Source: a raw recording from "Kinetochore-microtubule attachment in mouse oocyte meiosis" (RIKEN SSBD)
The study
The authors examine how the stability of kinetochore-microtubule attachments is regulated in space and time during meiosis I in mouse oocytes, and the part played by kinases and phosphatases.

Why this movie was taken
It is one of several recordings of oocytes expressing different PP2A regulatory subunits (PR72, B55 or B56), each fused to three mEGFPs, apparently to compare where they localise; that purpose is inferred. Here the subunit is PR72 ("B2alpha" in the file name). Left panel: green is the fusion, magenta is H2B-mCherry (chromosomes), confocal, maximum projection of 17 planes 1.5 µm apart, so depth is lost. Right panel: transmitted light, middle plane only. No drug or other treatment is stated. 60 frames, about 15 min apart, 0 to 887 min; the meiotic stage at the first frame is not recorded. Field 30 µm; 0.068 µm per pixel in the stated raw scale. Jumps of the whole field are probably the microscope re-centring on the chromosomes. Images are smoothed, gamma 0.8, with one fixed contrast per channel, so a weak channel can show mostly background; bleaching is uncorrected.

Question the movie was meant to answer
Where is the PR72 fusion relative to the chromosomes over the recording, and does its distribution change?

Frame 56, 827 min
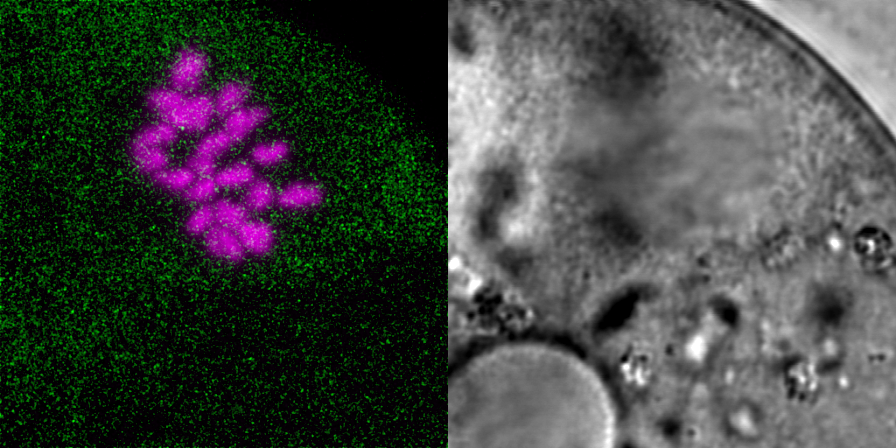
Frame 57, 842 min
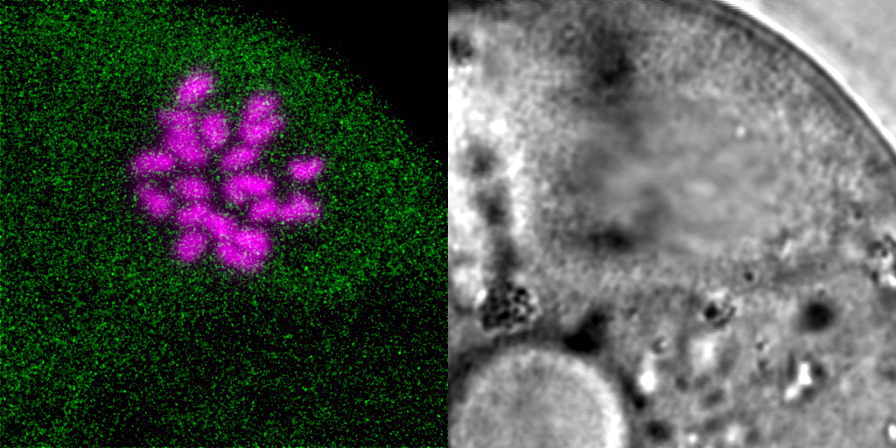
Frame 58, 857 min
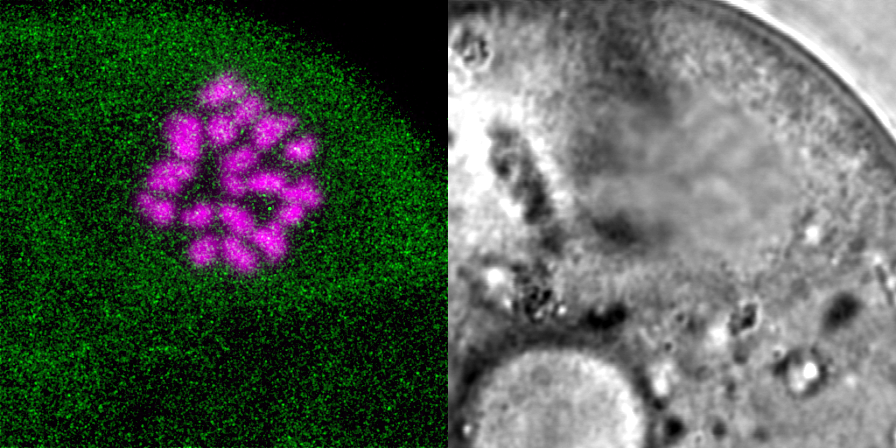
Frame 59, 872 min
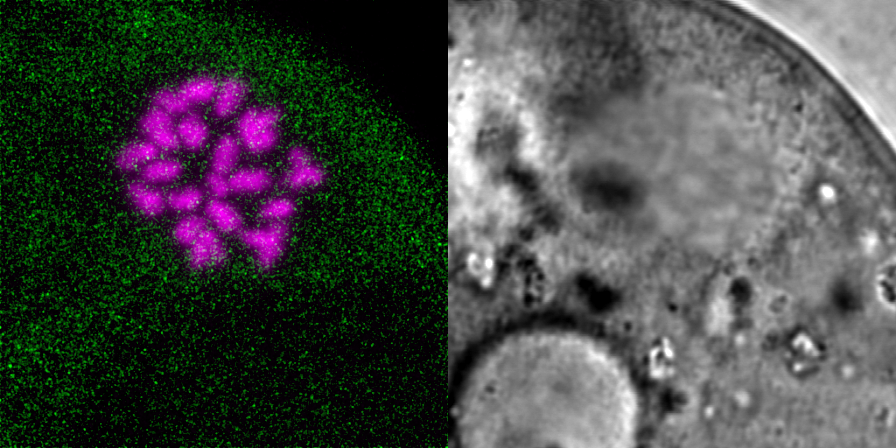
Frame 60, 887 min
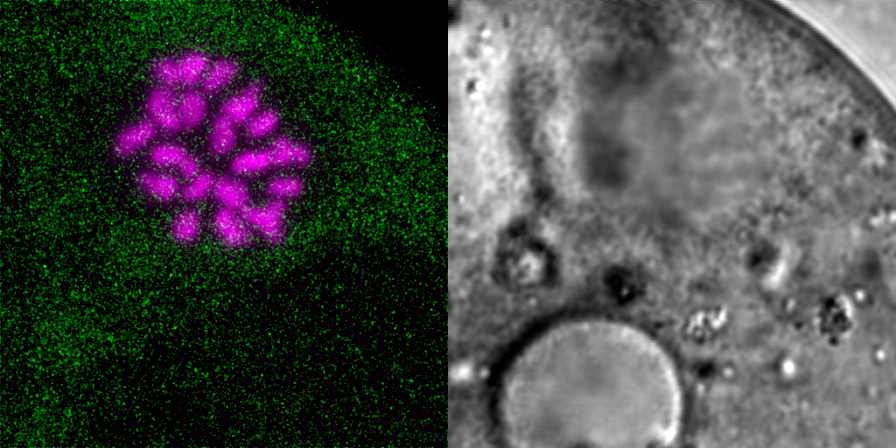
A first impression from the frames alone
The apparently lost alignment may be a plate or belt turning face-on. Seen: an oblique band at 827 min becomes a rounded rosette by 857 to 887 min. Gaps open inside it, several elongated dyads at its rim point outward, about 19 bodies can be told apart, and the overall size is nearly unchanged. The smooth zone looks rounder at 872 min. Established: a prometaphase belt or metaphase plate viewed along the spindle axis looks like a ring or rosette. Inference: the spindle may have turned toward end-on within 15 to 30 min, so part of the long alignment failure could be viewpoint. Labile attachments and real dispersal remain possible.

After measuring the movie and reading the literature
Egg chromosome band becomes rosette, perhaps by turning
In one mouse egg the chromosomes change from a slanted band to a round rosette in the last hour while the outline of the spindle region goes from oval to round, which fits the spindle turning toward the camera, but the tests disagree on details and a flattened 2D recording cannot show whether the chromosomes form a thin plate or a loose cloud.

First the limits. The test this claim needs, depth of each dyad or a pole marker, cannot be made from a maximum projection. Two weaker predictions of a turn failed: dyads do not look shorter, and their common direction does not weaken. The event was seen once, in 1 oocyte; neither of the 2 other oocytes that reached meiosis II repeats it.

What is seen: after anaphase I at 436 min, one chromosome set stays beneath the cortex. Between 827 and 842 min its aspect ratio falls from 1.62 to 1.18, stays at 1.15-1.19, then rebounds to 1.35 at the last frame; area barely changes. A similar opening occurs near 692 min, and outward rim dyads precede the rosette.

What favours a turn: the set stretches 1.22-fold perpendicular to the band, near the fibre direction, with 7% contraction along it. In transmitted light the organelle-free spindle zone shortens along its fibres from 16.5 to 12.2-12.8 µm while its width stays near 12 µm. This survived a threshold recalculated for each frame; a noisier ray measure agrees at the end. The same measure gives a ratio of 2.0-2.5 in 5 of 5 frames of B55 L19, where the plate is plainly edge-on. However, most of the shortening comes before the chromosomes change shape. I put turning as main cause at about 0.55, real rearrangement at 0.25 and spindle rounding at 0.15.

What turned is unresolved. Simulated thin discs go from 1.7-1.9 at 30° tilt to 1.1-1.2 at 60-90°; a loose cloud gives 1.2-1.3 at any tilt. Projection alone can therefore produce this change, which is the claim, but projection also hides the evidence that would decide it. If the true spindle were about 20 by 12.5 µm (my assumption, length from B55 L19), a zone length of 16.5 µm implies about 45° tilt, and an ordinary plate would project about 11 µm wide, near the 9.5-10.4 µm seen at 707-782 min (hand calculation). Viewpoint might then contribute to the earlier apparent misalignment too; equally, the spindle may be short and the chromosomes scattered. Published congression ends roughly 150 min after anaphase I, so lasting scatter would be abnormal.

The nearest paper opened reports that live metaphase II spindles rotate out of the image plane and images plates face-on deliberately. Nothing general is left as new. The practical lesson is limited: alignment in this oocyte should not be scored from the projection. The source paper could not be opened; its abstract concerns meiosis I. The original 17-plane stacks would settle plate against cloud.

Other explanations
1. Real loosening or rearrangement of labile dyads, about 0.25. For: contraction along the band, no foreshortening, dyads stay co-aligned, rosette-like shape also at 692 min, chromosome step later than the zone change. Against: the spindle zone gets shorter, not longer, along the stretch direction.
2. The spindle itself shortens and rounds without turning, with the chromosomes rearranging, about 0.15. For: smaller zone area (about 172 to 120 µm²); dyads keep their direction. Against: it does not by itself widen the set.
3. Focus change or roll of the whole oocyte, about 0.05 as sole cause. For: the large inclusion changes from dark to bright rim near frame 57. Against: a 17-plane projection should not be reshaped by refocusing. A whole-oocyte roll is also a viewpoint change and was not separated from a spindle turn.
Compatible with all: real misalignment earlier. Chromosome thickness / zone length is 0.51-0.75 at frames 41-54 against 0.22-0.52 in B55 L19, but a lasting tilt would inflate this too.

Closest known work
Nearest: PMC11423871 (passages opened; Sci Adv 2024). Live mouse metaphase II spindles often translated or rotated during imaging; those leaving the image plane were discarded; spindles within about 30° of the optical axis were used to image the plate's face. Same: meiosis II spindle turning and a face-on plate of separated chromosomes. Differs: resliced 3D stacks, spindle signal, no PR72. Left as new: only that one PR72-expressing oocyte may show it.
PMC6680117 (passages opened; EMBO Rep 2019): 3D tracking in mouse meiosis II; congression 70 ± 20 min after about 80 min of anaphase and interkinesis; plate within 1.9 ± 0.6 µm of the equator and 4.6 ± 0.6 µm of the axis. Same stage; orientation resolved in 3D.
PMC8448345 (passages opened; PLoS Biol 2021): arrested metaphase II spindle parallel to the cortex; rotation studied after activation, a different event.
PMC5432312 (abstract only): B55alpha knockdown impairs congression; different subunit and perturbation.

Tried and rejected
Circle fitting of the large inclusion to test whole-oocyte roll: fits jumped, scores 0.19-0.26, unusable; template matching of cytoplasm patches mostly weak. Radial order as a face-on sign: present before the rosette. Dyad orientation order and dyad length: came out against a turn, though the watershed merges touching dyads. Count of bodies: no clear change. First zone measure used a percentile threshold, which field content outside the egg could bias, and one outline (frame 57) was distorted; repeated with per-frame thresholds, and the shortening held. Fixed absolute thresholds failed in B55 L19, whose spindle texture is stronger, and were unstable at frames 57-60 in the main movie. The ray-edge measure is too noisy to date the change. Smooth-zone length along the plate normal, rather than along 165°, is less regular (11.3-13.9 µm at frames 57-60).

